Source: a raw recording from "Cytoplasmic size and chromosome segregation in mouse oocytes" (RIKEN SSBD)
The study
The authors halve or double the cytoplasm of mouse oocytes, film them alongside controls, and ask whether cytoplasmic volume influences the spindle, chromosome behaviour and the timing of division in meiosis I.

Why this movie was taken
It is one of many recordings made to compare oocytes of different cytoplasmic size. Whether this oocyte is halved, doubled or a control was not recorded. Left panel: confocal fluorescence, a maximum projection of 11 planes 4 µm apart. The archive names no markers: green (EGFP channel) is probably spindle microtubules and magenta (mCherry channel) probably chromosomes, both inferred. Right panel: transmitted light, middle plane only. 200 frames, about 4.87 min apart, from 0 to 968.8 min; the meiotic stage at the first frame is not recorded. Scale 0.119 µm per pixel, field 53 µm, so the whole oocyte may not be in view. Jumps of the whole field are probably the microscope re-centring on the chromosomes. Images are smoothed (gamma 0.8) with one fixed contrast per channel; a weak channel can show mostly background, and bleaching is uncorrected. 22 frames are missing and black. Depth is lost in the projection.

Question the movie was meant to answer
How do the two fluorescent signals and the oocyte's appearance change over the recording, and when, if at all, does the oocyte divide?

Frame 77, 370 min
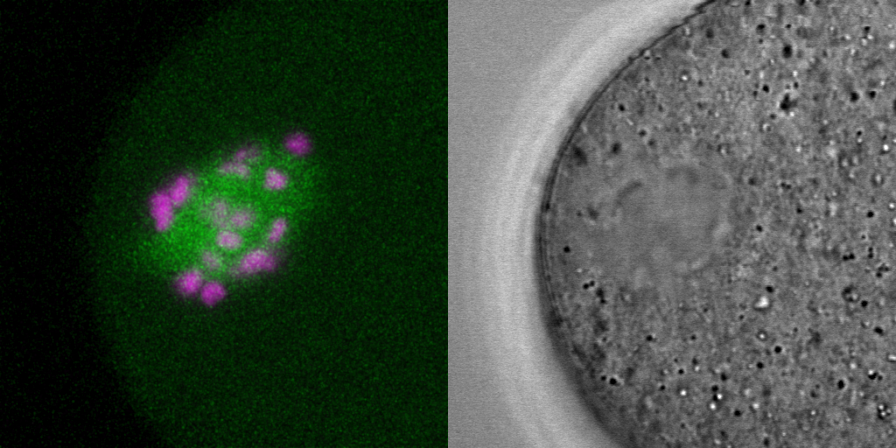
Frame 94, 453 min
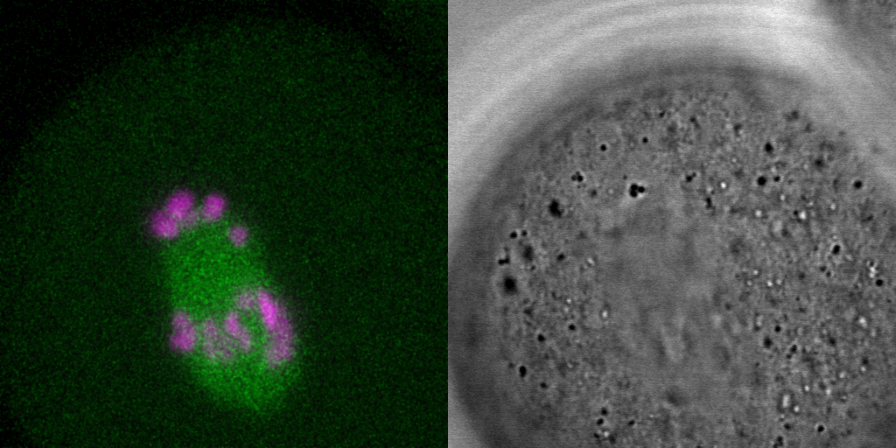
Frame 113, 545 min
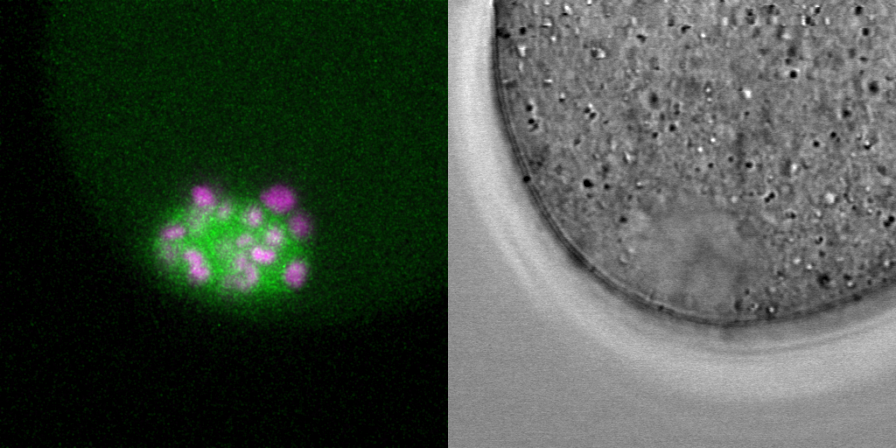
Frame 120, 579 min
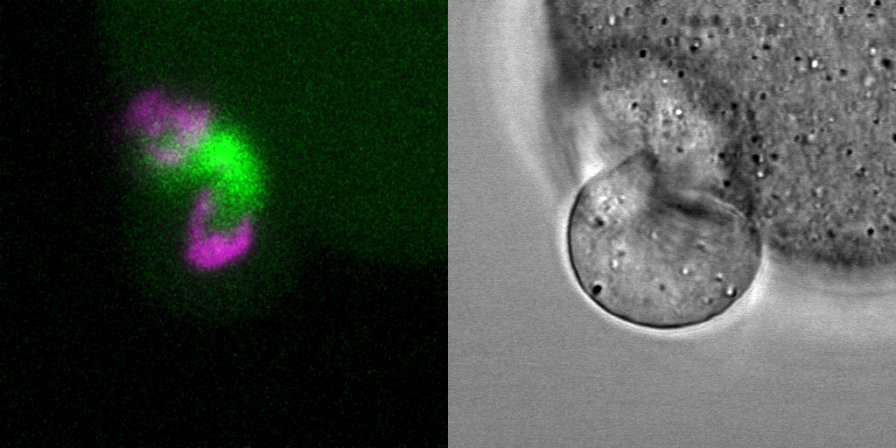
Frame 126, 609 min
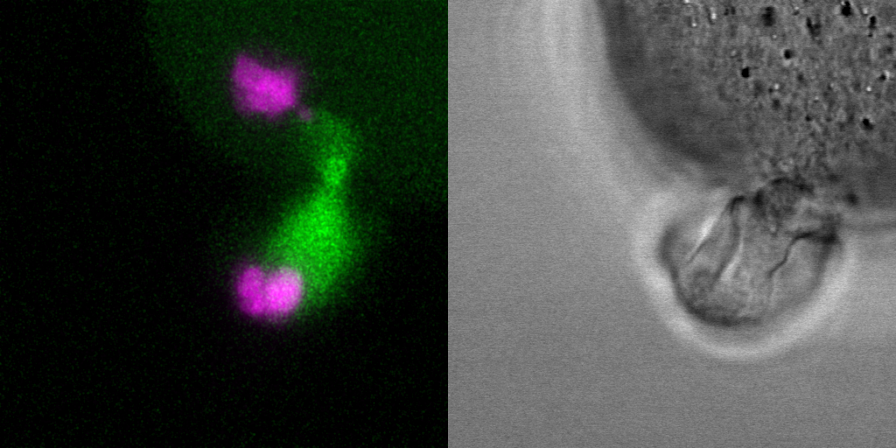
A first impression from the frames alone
Anaphase I begins although a group of bivalents had been parked at one pole for over 1.5 h. Seen: by 414 to 438 min four or five chromosomes sit at one pole and the rest form a band past midspindle, with almost clear spindle between. The group is still there at 453, 467, 497 and 526 min. Outlying chromosomes remain on the inner side at 545 to 550 min, and two sets are separating by 565 to 570 min. Known: rare misaligned bivalents are tolerated in mouse oocytes, and cytoplasmic volume affects checkpoint strength. Inference: either the checkpoint was weak or had decayed, or the polar bivalents held stable syntelic attachments that silenced it. The stranding is collective: several chromosomes go to the same pole within about 25 min, which suggests a shared cause such as a pole defect or where they sat on the ball when the poles formed.

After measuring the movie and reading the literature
Egg divides with chromosomes parked at one pole
In one mouse egg cell about a third of the chromosomes sat at one end of the division spindle for at least 100 minutes, and some still lay off that side when the cell began to separate its chromosomes about 40 minutes later.

First, the limits. The decisive tests, 3D tracking of every bivalent and a checkpoint marker, cannot be run on this projection. A co-segregation test from brightness came out against the whole group passing intact into the egg, though depth makes it weak. This is one oocyte of four movies.

In meiosis I the twenty paired chromosomes of a mouse oocyte should gather at the middle of the spindle before they separate. The first reader saw a group left at one pole and thought anaphase began with it there.

The group is real. From 424 to 526 min, in clear side view, one cluster lies at the inner pole and a band lies slightly past the middle, for most of that time 13-15 um apart with almost nothing between. The polar cluster carries about a third of the signal, some 6-7 bivalents by eye, more than the four or five reported. Projection cannot create that separation. None of three sibling movies shows a lasting group; in two of them chromosomes are near a pole early and align later.

Was it still there at anaphase? From about 521 min the spindle tilts towards the viewer, and after 535 min position along the axis is unreadable. Up to 535 min the two clusters approach no faster than tilt alone predicts. Without using an axis, 16-24% of chromosome signal lies outside the microtubule outline, on the inner side, at 545-565 min. Control oocytes never exceed 6.3%, and a tilted one stays below 1.5%. Two sets are apart at 570 min. Several bivalents were thus very probably off the equator at anaphase onset (0.85). Whether all 6-7 were is less sure (0.55): the outside share falls a little, and the two sets start with near-equal signal.

The cause is untested. A weak checkpoint and polar bivalents attached so that they send no signal both fit. A published argument puts the critical mass near eight signalling kinetochores per oocyte; 6-7 unattached bivalents would exceed it, which leans, by inference only, to attached but misoriented bivalents.

As a class the event is known. The study's own abstract says that cytoplasmic size limits the capacity to prevent anaphase with misaligned chromosomes. The nearest paper opened reports unaligned chromosomes at anaphase in 40% of oocytes with excess HSET, and a weak response to a few such bivalents is established. What is left as new is the size, one-sidedness and persistence of the group in this oocyte. Its size class is unrecorded and the source figures could not be seen.

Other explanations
1. Late, nearly complete congression at frames 111-117: about 0.15. For: 30-40 min available, equal red in early anaphase. Against: axis-free test.
2. Projection only: below 0.03 for 424-526 min, because projection shortens but cannot create a 13-15 um separation. For frames 110-117 the projection does hide depth, and only the axis-free test speaks there.
3. Weak or exhausted checkpoint versus stable misorientation at one pole: both fit. Polar bivalents look round and band bivalents stretched, an impression that was not measured. Needs Mad2 or kinetochore markers; not testable here.
4. Defective pole or position on the microtubule ball as shared cause: untested, no pole marker.
5. Phototoxicity or manipulation damage: about 0.1 as main cause; sibling oocytes aligned, but on other dates or fields and with unknown treatment.

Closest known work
Nearest paper opened: PMC5797964 (passages). Mouse oocytes overexpressing HSET enter anaphase I with unaligned chromosomes in 40% of cases after a modest delay, never in controls. Same event; differs in being induced, and the passages read speak of 'more than one' lagging chromosome, not of about a third at one pole.
Source abstract via the record (opened): same organism and event, stated for cytoplasmic size; no count or duration in the abstract.
PMC3220673 (passages opened): SAC 'escape' versus 'deceive', critical mass of about 8 kinetochores per oocyte, dilution by cell size. Here 6-7 bivalents would carry 24 or more kinetochores, so if unattached they should exceed it (inference).
PMC3898714 (passages opened): division unaffected by rare misaligned bivalents; few rather than many.
PMC7072534 (passages opened): review; size, local signalling, cyclin B1 and securin degradation before all kinetochores are perfectly attached.
PMC7253481 (passages opened): Prc1 depletion gives misalignment with checkpoint-dependent delay.
PMC2082075 (search hit, not opened).
Left as new: only the size, one-sidedness and persistence of the group, in one oocyte.

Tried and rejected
Red signal in the two anaphase sets as test of co-segregation: came out against intact co-segregation into the egg (0.49-0.57 early, 0.35-0.42 later, predicted 0.65-0.68), but is not decisive because L30 moves between 0.33 and 0.63 among frames with both sets in view. Set identity across frames 118-125 is also unsure, as the spindle turns. Chromosome counts in egg and polar body: unstable, 14-32 peaks. Axis split after frame 110: invalid. Peak counts as bivalent counts: 13-30 for 20 bivalents before anaphase, so the rise to 35 at frame 117 is only supportive. Signal share beyond 0.6-0.9 of the radius in the chosen direction: controls reach 0.23 because an edge-on plate also counts, so only the outside-outline share was used. Size class from the field of view: not possible. Not run: 3D tracking (raw stack not available).

